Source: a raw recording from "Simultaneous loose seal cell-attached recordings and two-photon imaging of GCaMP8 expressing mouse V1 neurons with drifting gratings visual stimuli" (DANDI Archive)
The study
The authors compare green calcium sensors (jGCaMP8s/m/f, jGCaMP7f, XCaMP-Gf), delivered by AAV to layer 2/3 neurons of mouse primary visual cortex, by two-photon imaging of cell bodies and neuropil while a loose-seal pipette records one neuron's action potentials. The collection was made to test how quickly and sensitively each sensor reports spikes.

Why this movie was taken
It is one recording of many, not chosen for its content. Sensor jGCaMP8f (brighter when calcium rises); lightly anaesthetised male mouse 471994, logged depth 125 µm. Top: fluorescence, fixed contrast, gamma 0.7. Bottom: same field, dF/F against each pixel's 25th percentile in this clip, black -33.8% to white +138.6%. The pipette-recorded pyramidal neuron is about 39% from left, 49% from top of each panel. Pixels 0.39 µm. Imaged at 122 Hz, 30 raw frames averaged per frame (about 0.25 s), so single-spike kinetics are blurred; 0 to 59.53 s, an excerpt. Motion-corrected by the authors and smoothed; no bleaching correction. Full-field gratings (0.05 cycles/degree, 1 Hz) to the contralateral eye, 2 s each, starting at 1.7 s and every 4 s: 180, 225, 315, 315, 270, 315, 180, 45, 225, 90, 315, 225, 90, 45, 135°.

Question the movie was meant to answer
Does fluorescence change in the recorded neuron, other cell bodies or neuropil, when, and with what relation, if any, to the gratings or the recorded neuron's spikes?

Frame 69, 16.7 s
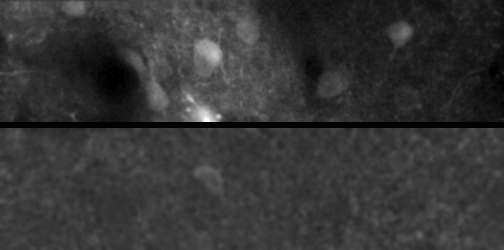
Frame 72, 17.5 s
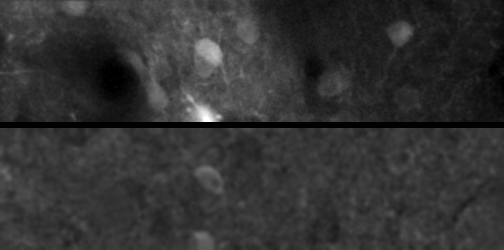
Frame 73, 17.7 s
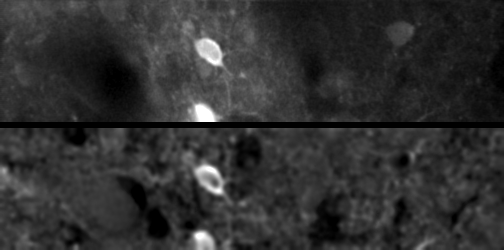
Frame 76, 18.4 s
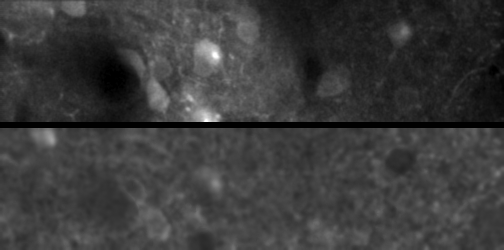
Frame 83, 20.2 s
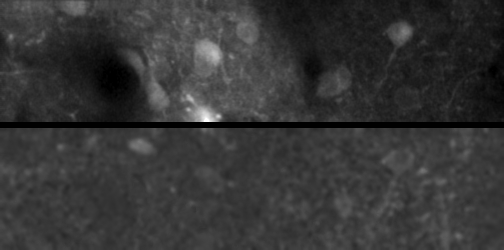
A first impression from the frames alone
The ring-like soma flares at every multi-spike epoch of the recorded neuron, including the early three-spike event the notes did not link. Seen in frames, with logged spikes: the ring-like soma is bright at 13.5 s, just after the pipette logs three spikes at 13.2 s. It is bright again at 45.3-45.8, 51.9-52.2 and 56.8-57.1 s, beside the three later bursts. That is four of four multi-spike epochs, in cells far apart in the field. It starts in the same frame or about one frame later, not clearly earlier. It also flares without logged spikes (12.5, 41.6, 48.7, 49.2, 55.1 s), so the relation is one-sided. Inference: shared input or a common network state; a synaptic link cannot be inferred. Clustering of both cells' activity after 41 s raises the chance of coincidence.

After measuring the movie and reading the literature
Two distant visual-cortex neurons active at similar times
In one minute of recording from a lightly anaesthetised mouse, a cell about 80 µm from the electrically recorded neuron brightened within about half a second of 4 of that neuron's 4 spike bouts (4 of 6 if closely spaced bouts are counted separately), which is only weak evidence that the two cells share activity.

The ring-like soma really flares. It lies about 80 µm from the recorded neuron and reaches 43, 104, 56 and 62% above baseline near the bouts at 13.2, 44.8, 51.9 and 56.6 s, while its neuropil shows 5-25%. The outline is sharp and neighbours stay put, so this is calcium in that cell.

Whether it follows the recorded neuron's firing is much less certain. The '4 of 4' depends on merging spikes at 52.6 and 53.6 s into the preceding bout; kept separate it is 4 of 6, because neither has its own flare. Sliding the four merged bouts along the movie matches the observed response in 1-1.5% of shifts, 1.5% when corrected over 11 cells. With six bouts the corrected value is 7%. Within the active period after 41 s it is 4% for three bouts and 39% for five. A window open on both sides gives 12.5% for those three. Frame by frame, though, the two somata remain correlated after the field mean is removed (0.46 overall, 0.39 after 41 s), more than at any shift.

The timing is loose: 0 to 2 frames after the first frame of a bout, with separate ring transients before two bouts. The newly linked 13.2 s event is weak on the recording side, since the recorded soma barely changes there and the spikes come from an approximate log.

All four bouts and seven of nine ring transients fall in the grey gaps between gratings, which the first reader did not say. Shifts by whole stimulus cycles do not reproduce the overlap, so this is not the full answer.

The cause is untested. A common network state is the reader's inference, but the rest of the field shows no significant rise at the bouts here (p 0.13) or in four other movies. I put unspecified shared modulation at 50% and chance at 38%. Synaptic drive cannot be tested with 0.25 s frames and is improbable, since driving one V1 neuron recruits under 1% of neighbours.

In those four movies, 0 of 9 bystanders flared at every bout; the two nominal excesses were chosen from the map that shows them. The decisive test, all recordings of this cell at 122 Hz, could not be run.

The source passages read analyse recorded cells only. Cell-to-cell correlation in V1 layer 2/3 under light anaesthesia is known (PMC5519560). What remains is one weakly powered example.

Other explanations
1. Chance overlap with few bouts and clustering after 41 s: about 38%. For: active-period p 0.03-0.05 for three bouts and 0.10 for five; 0.39 corrected; one-frame window 0.047; 0 of 9 bystanders elsewhere at every bout. Against: leave-one-out p 0.010-0.015; pair correlation above all shifts.

2. Shared timing in the grating-free gaps as the whole cause: about 9%. For: 4 of 4 bouts and 7 of 9 transients in gaps. Against: 0 of 11 shifts by whole 4 s cycles reach the observed 48 (largest 23.8); random gap frames p 0.003, stratified by period 0.017, active period only 0.049.

3. Direct synaptic drive: about 2%. For: post-bout but not pre-bout excess. Against: flares without bouts, lags scattered over 0-0.5 s, rarity of single-cell recruitment (PMC5911487). Order at synaptic time scales is untestable at 0.25 s.

4. Focus, motion or neuropil leak: about 1%. Real shifts at 2-9 s and 17.7 s are outside the four flares; some focus/neuropil change at 44-46 s is far smaller than the 104% flare.

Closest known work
Nearest: PMC5519560 (opened by keyword). Mouse V1 layer 2/3, gratings, light anaesthesia; cell-to-cell and neuropil noise correlations over at least 200 µm. Same area, state and kind of relation; differs in using populations and calcium on both sides. What is left as new: only one example pair with one cell's spikes read by pipette.
PMC6557841 (opened by keyword): V1 layer 2/3 pyramidal cells couple to the network under anaesthesia; measured with ECoG and membrane potential.
PMC5911487 (opened by keyword): one V1 neuron driven while neighbours are imaged, under 0.75% followers within about 200 µm; causal stimulation, not natural bouts.
PMC4830828 (opened by keyword): barrel cortex at 0.5% isoflurane is sparse and desynchronised; synchrony appears at higher dose. This speaks against assuming a strong shared state here.
PMC10060165 (opened by keyword): source of the data; pair relation not found in passages read.

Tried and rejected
Neuropil leak: subtraction leaves the effect. Focus or motion: outline and neighbours stable. Single spikes: no ring response at 18.4, 19.5, 29.3 s; small ones near 43.9, 48.4, 48.9 s. Field-wide rise at bouts: not significant, which removes support I first gave to network state. Stimulus phase. Multiple cells and separated bouts. Pre-bout window (a first attempt in a check failed with an error). Averaging 30 frames could turn activity up to about 0.25 s apart into the same frame and hides order, but cannot create an isolated somatic flare. A 60 s excerpt with four bouts could produce the association by chance. Single optical plane; no projection.

